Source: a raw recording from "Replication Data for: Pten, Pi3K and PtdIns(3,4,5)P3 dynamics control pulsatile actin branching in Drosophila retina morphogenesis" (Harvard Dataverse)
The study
The authors film living Drosophila retinas (pupal, inferred; exact age not recorded) by confocal microscopy, comparing wild-type eyes with eyes altered for Pten, Pi3K or Rac, using reporters of junctions, F-actin, myosin II and related signalling.

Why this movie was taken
It is one of many recordings in that collection, here a wild-type eye with two reporters; it was not selected for a particular event. Single face-on view of ommatidia. Green: Sqh::GFP, the myosin II regulatory light chain. Magenta: GMR-driven Lifeact::Ruby, F-actin. Overlap is white. In general, each ommatidium shows four cone cells inside two primary pigment cells, surrounded by lattice cells and bristles. 60 frames, 62.8 s apart, 0 to 61.8 min. Scale given as 0.141 µm per pixel; whether this is before or after downscaling is unclear. No stimulus is recorded. Stacks were z-aligned, Gaussian-smoothed, projected and drift-corrected, so depth is lost and black margins are padding. Contrast is fixed and linear per channel. The eye is curved and the slab thin, so dark edges, changes in visible area or fading can reflect focus drift or bleaching; sudden whole-field jumps are probably stage, focus or animal movement.

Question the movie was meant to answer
How are myosin II and F-actin distributed in the cells of a wild-type retina, and do their levels or the cell contacts change over about an hour?

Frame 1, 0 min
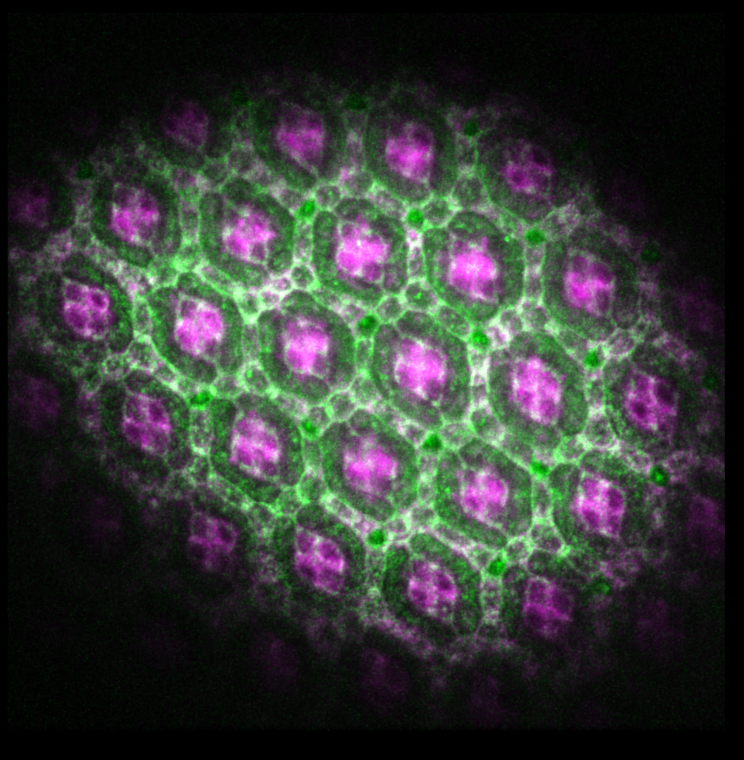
This is a fly eye epithelium still being shaped, in which actin and myosin II set the tension and length of cell contacts. Each ommatidium already has its core plan: four cone cells at the centre, two primary pigment cells wrapped around them, and a single-file lattice of pigment cells with bristle groups at some corners. The lattice is not finished, though. Several sides still hold two cells end to end, where the completed pattern has one secondary cell per side after surplus cells die [PMC2895643].

Lifeact is strongest over the cone cells, whose clusters resolve into four lobes in many units. Part of that could reflect driver strength or actin from other depths in the projection. Sqh is spread as grainy signal through the primary cells and concentrates along their outer borders and the lattice contacts, where it overlaps F-actin, as expected of contractile actomyosin at junctions. Compact Sqh-rich spots with little Lifeact mark probable bristle cells; low Lifeact there may mean weak GMR expression rather than little actin. Small Lifeact-rich cells sit against two of these bristles.

In other work on this tissue, lattice cells pulse their medial actomyosin and their contacts alternately contract and grow [PMC12848579]. One frame cannot show pulsing; the next hour tests whether these contacts and their actomyosin fluctuate, remodel or hold steady.

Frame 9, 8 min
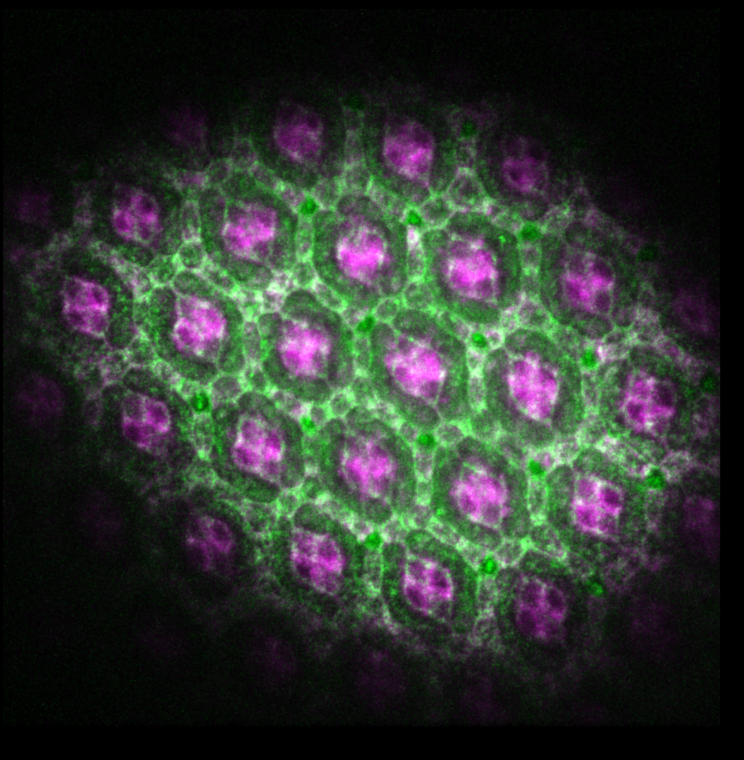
The lattice cells turn over their actomyosin within minutes, each on its own timing. On the side between the central ommatidium and its right-hand neighbour, two lattice cells lie end to end, separated by a Sqh-rich contact. Both carry strong overlapping Lifeact and Sqh for the first few minutes, then their Lifeact falls and leaves dimmer interiors with borders still marked by Sqh. The corner cell beside the bristle at the top of that side is strongly Lifeact-rich from about 2 to 7 min and has dimmed by 8–9 min.

One ommatidium away, a small lattice cell against an upper bristle is Lifeact-rich from the start and grows more intense, gaining Sqh as well by 8 min. Because neighbouring cells change in opposite directions, bleaching or a uniform focus shift cannot explain both, although local depth changes might contribute.

This fits local assembly and disassembly of cortical actin; one rise or fall does not establish a repeating pulse. Cone quartets, primary-cell pairs and bristle positions persist, and I see no neighbour exchange yet, so force fluctuations are so far being absorbed without rearranging the lattice. The slow dimming toward the margin and sharper cone-cell lobes in some units probably reflect a drifting focal plane.

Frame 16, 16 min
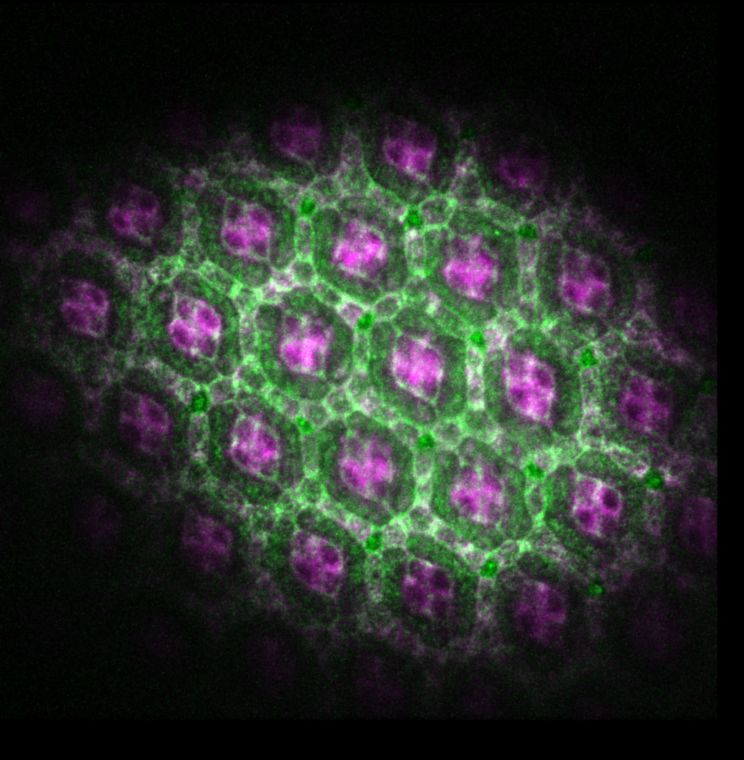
A lattice cell beside an upper bristle is closing its apex, the first sign that the lattice itself is changing. At 8 min this small Lifeact-rich cell still separates the bristle from the longer lattice cell next to it. By 13–16 min its bright profile has shrunk to less than half its starting size and become a compact spot where Lifeact and Sqh overlap strongly. The longer cell's end advances toward the bristle as the small cell narrows. Myosin concentrating in a shrinking apex fits contraction rather than simple actin dispersal. Surplus lattice cells are removed by apoptosis at this stage in other work [PMC1950886], so this is probably a cell being pruned, although no death marker is imaged and the cell could be sinking without dying.

Elsewhere the turnover is reversible. The two lattice cells between the central ommatidium and its right-hand neighbour, dim around 9–10 min, begin regaining Lifeact and are filling again by 15–16 min. The corner cell above them is at its dimmest near 10 min and brightens steadily to 16 min, so a return after its early bright phase fits a pulse, but one return is not a rhythm.

Cone quartets and primary pairs persist. The broader loss of signal toward the edges is probably focus or curvature.

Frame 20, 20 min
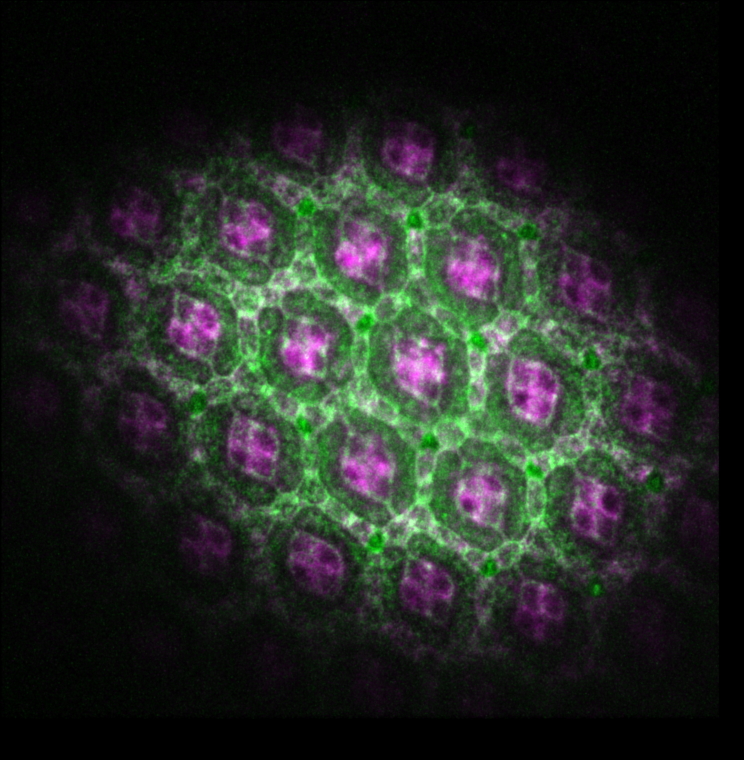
The lattice cells are still turning over their actomyosin one cell at a time. Beside the bristle at the corner between the central ommatidium and its right-hand neighbour, Lifeact, rising since about 10 min, reaches a compact peak at 17–18 min and stays high to 20 min in a looser patch. The surge therefore builds over roughly seven minutes, with only its last step abrupt. The Sqh-rich bristle next to it barely changes, so this is probably local actin assembly, though a shift in apical height could add to it.

The two end-to-end lattice cells below this corner are both strongly filled around 17 min. By 20 min the lower one is more outlined, so the pair do not disassemble together. Above the left central ommatidium another lattice cell fills with Lifeact around 16–18 min and is fading by 20 min. Overlapping signal also strengthens where lattice cells meet beneath the two lower central ommatidia, clearest at 19 min.

The constricting cell at the upper bristle is now a small Lifeact-rich remnant, and the longer lattice cell reaches nearly to the bristle, consistent with continued loss of its apex. I see no other change of neighbours. The sharper cone-cell lobes in several units probably reflect focal depth.

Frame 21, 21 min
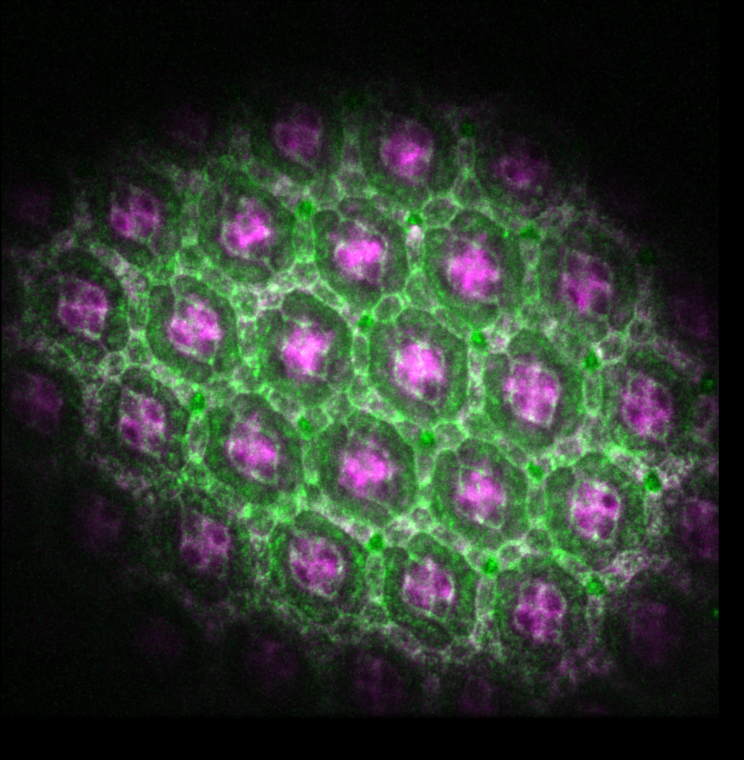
The tissue itself probably changed little in this minute; what changed is mainly the depth being sampled. Within one frame, junctional Sqh and Lifeact sharpen around peripheral ommatidia on opposite sides of the eye, while the central cone quartets lose their distinct lobes and merge into more solid Lifeact-rich cores. A curved epithelium sampled slightly deeper would do this, because the outer cells' apices enter the slab as the central ones begin to leave it. Coordinated myosin recruitment at the rim is a much less likely explanation.

The newly resolved outer ommatidia have the same primary-cell pairs, lattice cells and bristles, so the plan extends beyond the centre. The fading of overlapping signal in the cells right of the central ommatidium, and at the contacts beneath the lower central pair, cannot now be read as disassembly alone. The Lifeact-rich remnant of the constricting cell at the upper bristle looks larger and brighter again. That is probably its body lying just beneath the surface, brought into view by the deeper slab, rather than new actin assembly; it would fit a cell leaving the epithelium basally. No other contact is clearly lost or exchanged.

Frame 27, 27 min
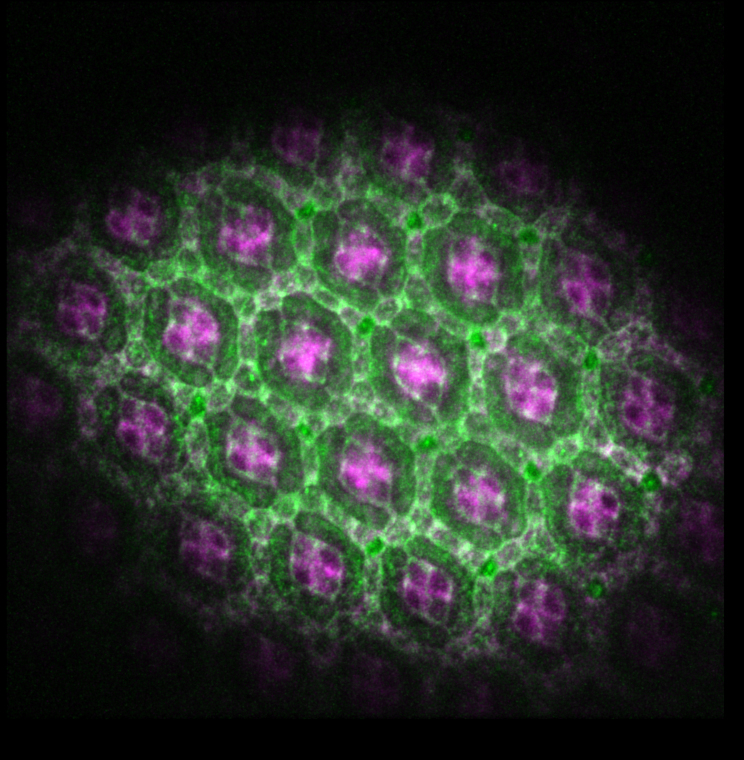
A lattice cell has left the apical surface. The Lifeact-rich remnant at the upper bristle is still visible at 23 min, is gone by about 25 min, and by 27 min the longer lattice cell meets the bristle directly, outlined by Sqh along its whole length. This gives the two a new contact, so the side now holds one cell instead of two, as in the finished lattice. The apex took roughly fifteen minutes to close after its myosin became concentrated. Pruning of a surplus cell is the probable cause; the movie shows the apex disappear but not the cell's death.

Elsewhere the changes stay reversible. The corner cell right of the central ommatidium dropped at the depth change near 21 min, and rises slightly to a compact patch at 24 min before loosening. The rise is small and follows a depth jump, so it is weak evidence for a second surge.

Farther right, an elongated lattice cell leading to a peripheral bristle is dimmer around 24 min, then gains Lifeact overlapping Sqh by 26–27 min, out of step with the corner. Probably each cell regulates its own actomyosin. Cone lobes sharpen again in some central units while outer junctions fade, consistent with the sampled depth partly shifting back.

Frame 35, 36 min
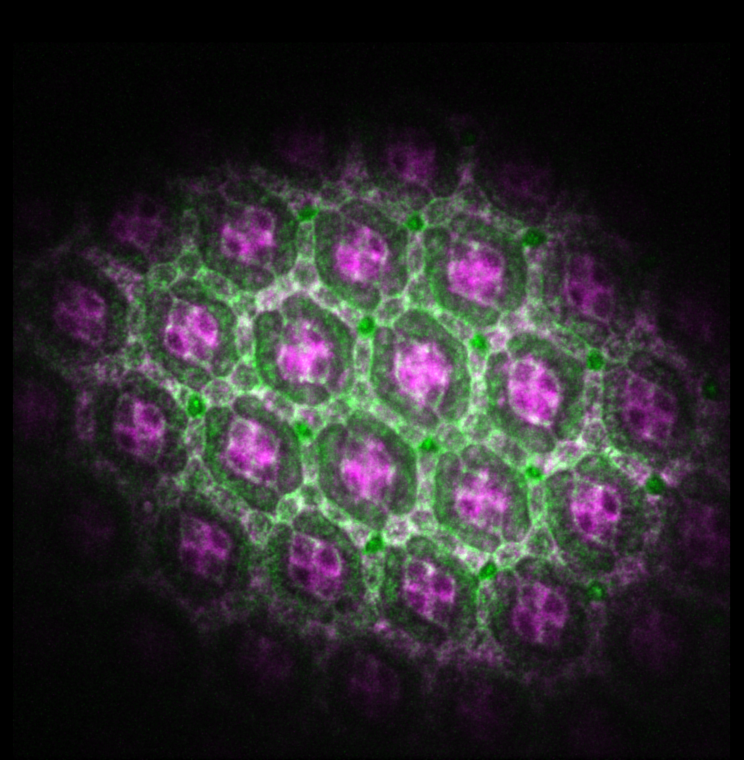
The lattice cells keep assembling actin locally, but much of the brightening at 30 min is not theirs. Within one frame Lifeact rises by about a third to a half everywhere, even in the empty margin, while Sqh holds steady in the lattice and falls in the empty margin. That is probably a change of imaging settings. It is no evidence for a tissue-wide gain of actin or for myosin leaving the primary cells.

Allowing for that step, the cells above the left central ommatidium were already Lifeact-rich by 28–29 min. Different members of the group are brightest at 31–32 min and at 35–36 min, so the area looks continuously active because its cells take turns. The corner cell right of the central ommatidium shows no separate surge once the step is allowed for. The cell beside the bristle below the right-hand neighbour does: its Lifeact climbs to about 34 min and weakens by 36 min, while the elongated cell leading to the peripheral bristle keeps Lifeact near its bristle end.

The six-sided cell below the end-to-end pair has a wide apex ringed by Sqh at 31 min and narrows by roughly a sixth by 36 min, with neighbours unchanged. Such shrinking without lost contacts is what reversible contraction predicts.

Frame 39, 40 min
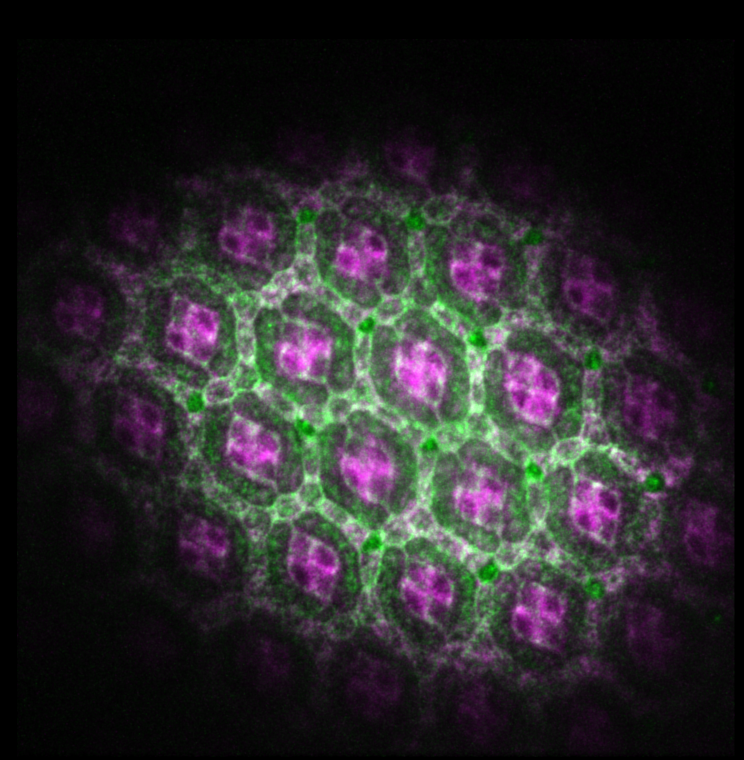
Lattice cells are contracting and relaxing individually, and their apical size changes with them. The six-sided cell below the end-to-end pair right of the central ommatidium narrows from its wide state near 31 min to about two thirds of that area by 39 min, and the lower cell of the pair is narrow too, with strong Sqh around it. Both keep their neighbours, so these look like contractions rather than cells being lost.

The corner cell beside the bristle above them gains Lifeact from about 36 min and is high at 39–40 min, partly overlapping Sqh. It was last clearly this strong near 17–20 min, so its surges recur, but at long spacing and without an established period.

Other cells follow their own timing. The cell at the junction below the right-hand neighbour, filled with overlapping Lifeact and Sqh at 36–38 min, becomes a dim interior ringed by strong signal by 39–40 min. Its medial actomyosin has probably disassembled while the junctional pool remains. A corner cell beneath the lower central pair changes from a compact Lifeact-rich profile at 36–37 min to a broader, dimmer one, perhaps as its cortex relaxes. In the group above the left central ommatidium, Lifeact is strongest along the lower cells at 37–38 min, then more outlined. I see no neighbour exchange in this interval.

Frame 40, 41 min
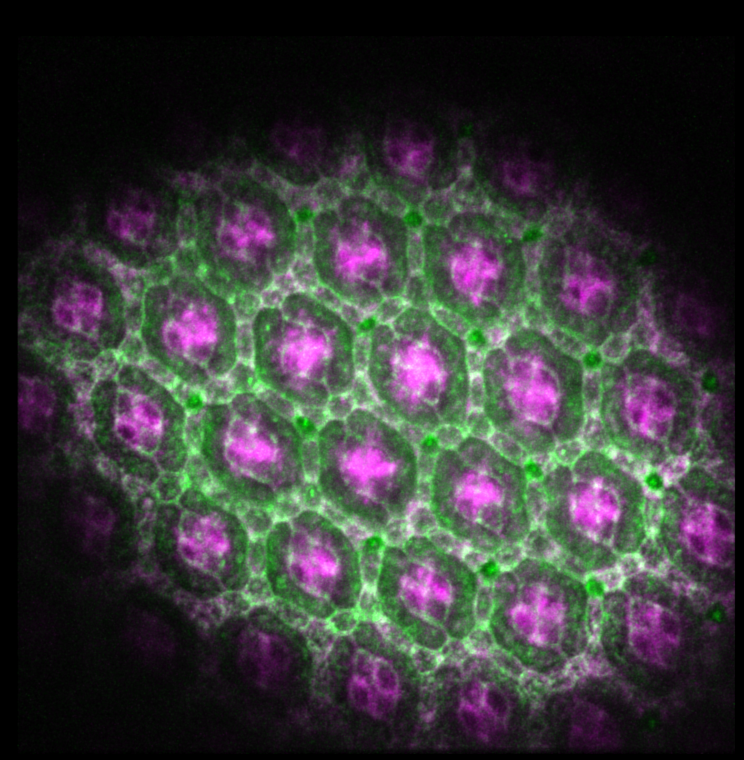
The retina probably did not change its actomyosin everywhere in this one minute; the sampled depth moved, much as at 21 min. Outer ommatidia on opposite sides gain sharp Sqh-lined primary-cell borders and lattice outlines together, while the central cone quartets merge into solid Lifeact-rich cores. A slightly deeper slab through a curved eye explains both. The cores may include actin at the apices of photoreceptors, which lie beneath the cone cells and where GMR is also active, but the projection cannot separate them.

The lattice cell below the right-hand neighbour loses much of its bright ring, and the group above the left central ommatidium dims to outlines. Both could be disassembly, but neither can be separated from the depth change. Lifeact-rich cells beside two bristles toward the lower right show that the outer lattice also varies from cell to cell, though their timing is unknown. Shared cells retain their neighbours, so I see no exchange in this minute.

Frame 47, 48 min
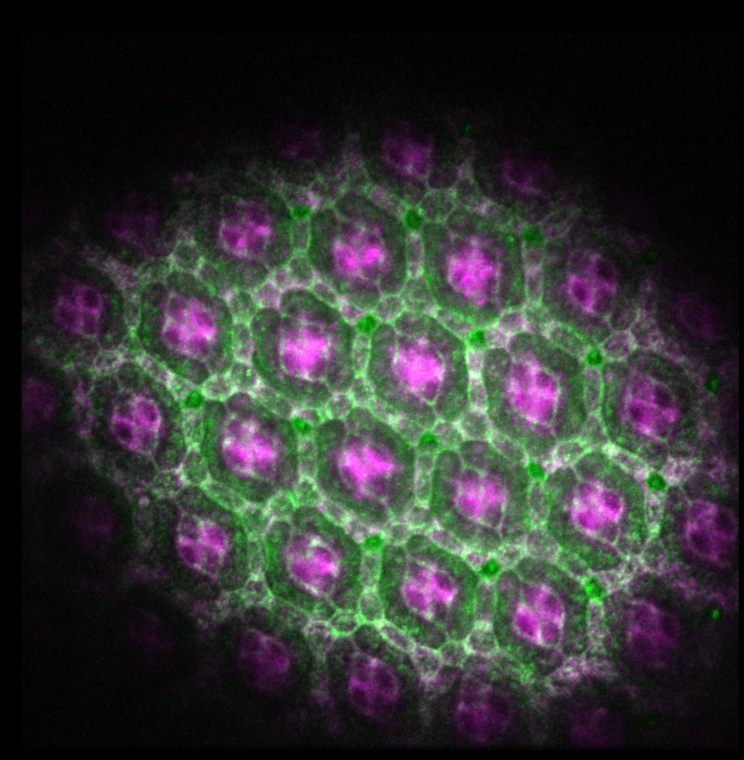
The lattice cells relax and contract on separate schedules, now with clear changes in apical size. Between the central ommatidium and its right-hand neighbour, the two end-to-end cells stay mostly outlined through 45 min, broad and boxy, with the brightest overlapping Lifeact and Sqh on the short contact between them. That junction is probably where their actomyosin is concentrated while their interiors are relaxed. The six-sided cell below them widens steadily, gaining roughly a third in area between 42 and 48 min, so its earlier narrowing was reversible. The corner cell above the pair shows no clear surge and is at a low by 48–49 min.

Lattice cells above the left central ommatidium fill with Lifeact around 44–47 min. Beneath the lower central pair, some cells are still partly filled near 44 min and return toward outlines by 47 min, so neighbouring groups are again out of step.

Toward the lower right, the actin-rich cells beside two bristles persist for several minutes and fade by 46–48 min. Disassembly may contribute, but outer ommatidia dim while central cone lobes sharpen, so the sampled depth is probably drifting back. Cone quartets, primary pairs and bristle positions persist, and no further cell is seen to leave the lattice.

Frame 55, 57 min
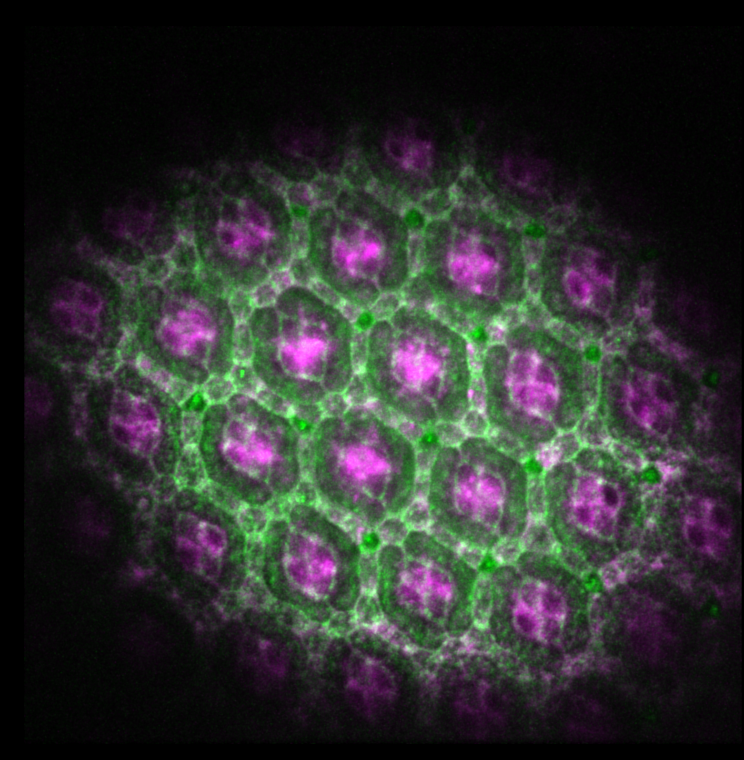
A lattice cell contracts while its contacts hold. The six-sided cell below the end-to-end pair, wide at 51 min, loses more than a third of its apical area by 57 min and becomes a small rounded profile; its Lifeact rises over the same minutes. It has narrowed and widened before, so this is probably another contraction rather than extrusion.

Beside the bristle below the right-hand neighbour, a corner cell gains a compact Lifeact-rich patch by 52–53 min that lasts through 57 min, while the strong overlapping signal beside the next bristle outward weakens by 57 min. These opposite changes favour local control. The corner cell right of the central ommatidium brightens from its low near 49 min to a peak around 54 min, then weakens, about fifteen minutes after its last strong phase.

Small Lifeact-rich spots with little Sqh appear intermittently at 52–57 min along the border where the end-to-end cells meet the central ommatidium's primary cell. They may be brief actin assembly or an actin-rich protrusion at that contact.

In the ommatidium to the lower right, one cone cell's interior darkens from about 48 min relative to its siblings. The same cell darkened before the depth resets at 21 and 41 min and brightened at each, so focal drift or tilt is more likely than actin loss.

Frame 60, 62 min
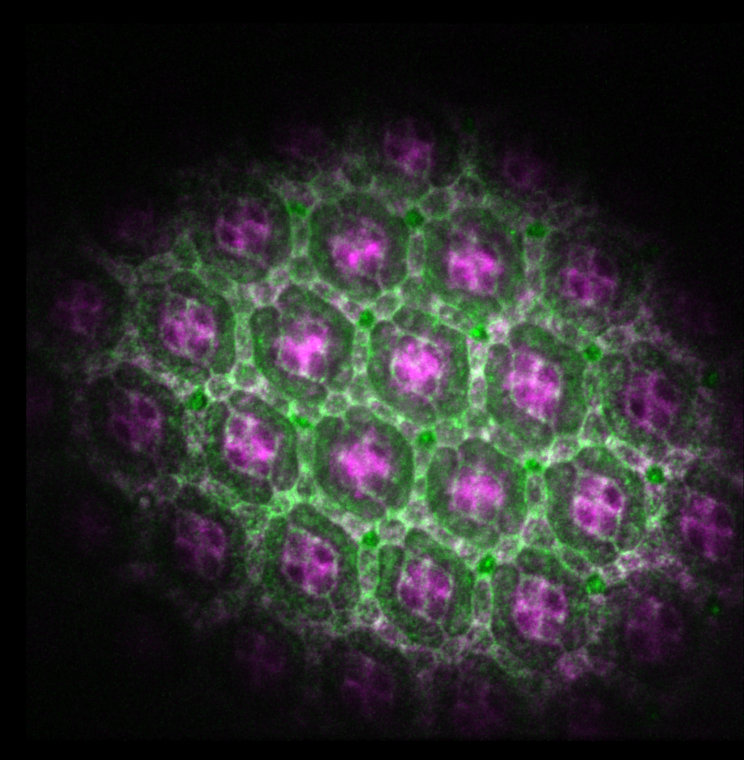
The lattice cells end the hour still rebuilding their actomyosin cell by cell. The six-sided cell below the end-to-end pair reaches its smallest apex and strongest Lifeact around 58–59 min, then starts to widen and dim by 62 min, with the same neighbours. The corner cell beside the bristle below the right-hand neighbour loses its compact Lifeact patch by about 60 min, so that accumulation was temporary.

In the end-to-end pair right of the central ommatidium, the Lifeact-rich border spots disappear after about 57 min, leaving outlined cells with overlapping Sqh, probably as those patches disassemble while junctional actomyosin remains. The corner cell above is low at 58–61 min and brighter only in the last frame, too late to call a new surge. Its activity is recurrent but irregular.

The dark cone cell toward the lower right partly regains Lifeact by 62 min, weakening the idea of lasting apical actin loss. Lower-left ommatidia dim in both channels, probably from depth. At the upper bristle, the long lattice cell still meets the bristle where a small cell once lay, so that loss was lasting. In the central lattice I see no other change of partners: fluctuating actomyosin accompanies reversible changes in cell size, with one cell removed.

